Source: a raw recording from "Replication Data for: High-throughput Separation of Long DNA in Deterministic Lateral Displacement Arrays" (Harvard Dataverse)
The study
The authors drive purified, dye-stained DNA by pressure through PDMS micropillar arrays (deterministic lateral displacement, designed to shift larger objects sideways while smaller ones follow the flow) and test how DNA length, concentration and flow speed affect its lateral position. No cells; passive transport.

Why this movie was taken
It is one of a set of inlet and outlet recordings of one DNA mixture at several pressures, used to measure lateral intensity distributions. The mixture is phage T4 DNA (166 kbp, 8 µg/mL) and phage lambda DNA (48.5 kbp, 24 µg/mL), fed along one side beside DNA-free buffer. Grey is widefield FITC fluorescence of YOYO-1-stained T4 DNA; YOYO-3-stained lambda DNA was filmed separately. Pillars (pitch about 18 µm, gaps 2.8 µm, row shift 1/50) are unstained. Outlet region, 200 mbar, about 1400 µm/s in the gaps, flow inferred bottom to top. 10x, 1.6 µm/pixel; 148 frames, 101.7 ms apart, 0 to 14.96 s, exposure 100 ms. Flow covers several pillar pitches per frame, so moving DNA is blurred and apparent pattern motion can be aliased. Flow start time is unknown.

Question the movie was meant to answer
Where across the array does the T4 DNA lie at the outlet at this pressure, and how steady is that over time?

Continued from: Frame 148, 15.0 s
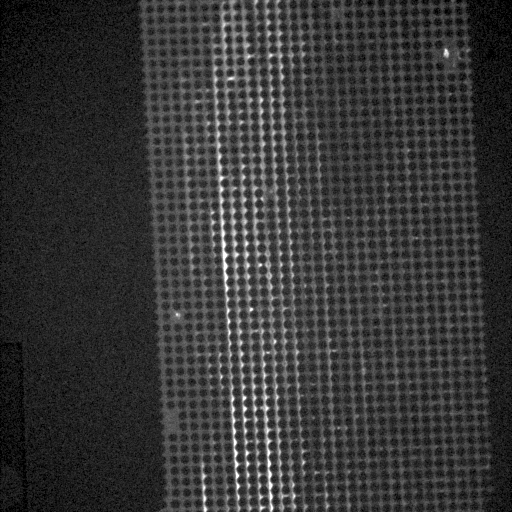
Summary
Pressure drives YOYO-1-stained T4 DNA through a pillar array with no cells, where a molecule's path depends on its effective size. Compact or small objects should zigzag with the flow, and larger ones should be bumped along tilted lanes (PMC7770818). T4 coils are soft, so shear probably changes their effective size.

Flow was established from the start. T4 stayed in an off-centre band while its supply pulsed between lanes and varied about twofold in total. It filled three to five lanes at 0 s, about six at 4.3 s, and was dominated by one at 9.6 s. Another lane carried successive dense groups from about 11.3 to 12.7 s, followed by about eight shared lanes at 14.1 s and a new wall-side train at 15.0 s. Fronts mostly moved at 0.9 to 1.3 mm/s, at or a little below the stated gap speed and slowest near the downstream end. Some strays crossed nearly the whole field in single lanes at a steady 1.3 to 1.5 mm/s (6.5 to 7.0 s, 7.8 to 8.4 s, 11.9 to 12.6 s, 13.4 to 14.0 s), which favours bumping. Other molecules slowed to a few tenths of a millimetre per second beside the pillars, as zigzagging ones should. Most lane differences were already present as DNA entered view, so they arose upstream.

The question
This movie answers the position question clearly and the steadiness question largely. T4 lies mainly between about one fifth and just under half of the way across from the near wall, with its median near one third and weaker strays on both sides. The frames at 0.0, 4.3, 9.6, 12.4 and 15.0 s all show this. The band's centre held within about one lane for 15 s with no net drift, but its width and brightest lane changed within about a second (one lane at 9.6 s, several at 4.3 and 15.0 s), so a profile should average many frames. Drift slower than the recording cannot be excluded. Lambda outlet recordings at 100 and 1000 mbar lie deeper, with medians a little past halfway, which fits T4 being displaced toward the near wall. Without the inlet and the 200 mbar lambda recordings, however, the displacement and separation at this pressure remain unmeasured.

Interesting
First, dense T4 runs 0.4 mm to over 1 mm long within one lane (9.6 to 10.4 s, 11.3 to 12.7 s), too long for one molecule. They could be crowded or entangled trains, or an uneven feed. I am confident they hold many molecules, but unsure why. Diluting the DNA and filming inlet and outlet together would test this.

Second, bridges between lanes are of at least two kinds. Some stay at one pillar throughout, and some for a few tenths of a second (14.3 to 14.6 s), so DNA is probably adsorbed or hooked there. At one fixed site the wall-side lane dims by about a fifth while its deeper neighbour brightens (4.4 to 6.2 s), so diversion is likely. Many other bridges creep downstream about a row per frame, and one is the end of a molecule that slowed and stepped toward the next lane at 3.5 s, probably a zigzag step. High-magnification, short-exposure tracking and a changed surface coating would separate zigzagging from snagging.

Third, weak T4 streaks run several to about ten lanes deeper than the core (0.0, 6.2, 12.4 s) and move somewhat more slowly, mostly 0.7 to 1.0 mm/s. They may be broken or stretched molecules with a smaller effective size, or DNA that entered there. Confidence is low. Sizing DNA collected from each side on a pulsed-field gel, and tracking single molecules from the inlet, would distinguish these.

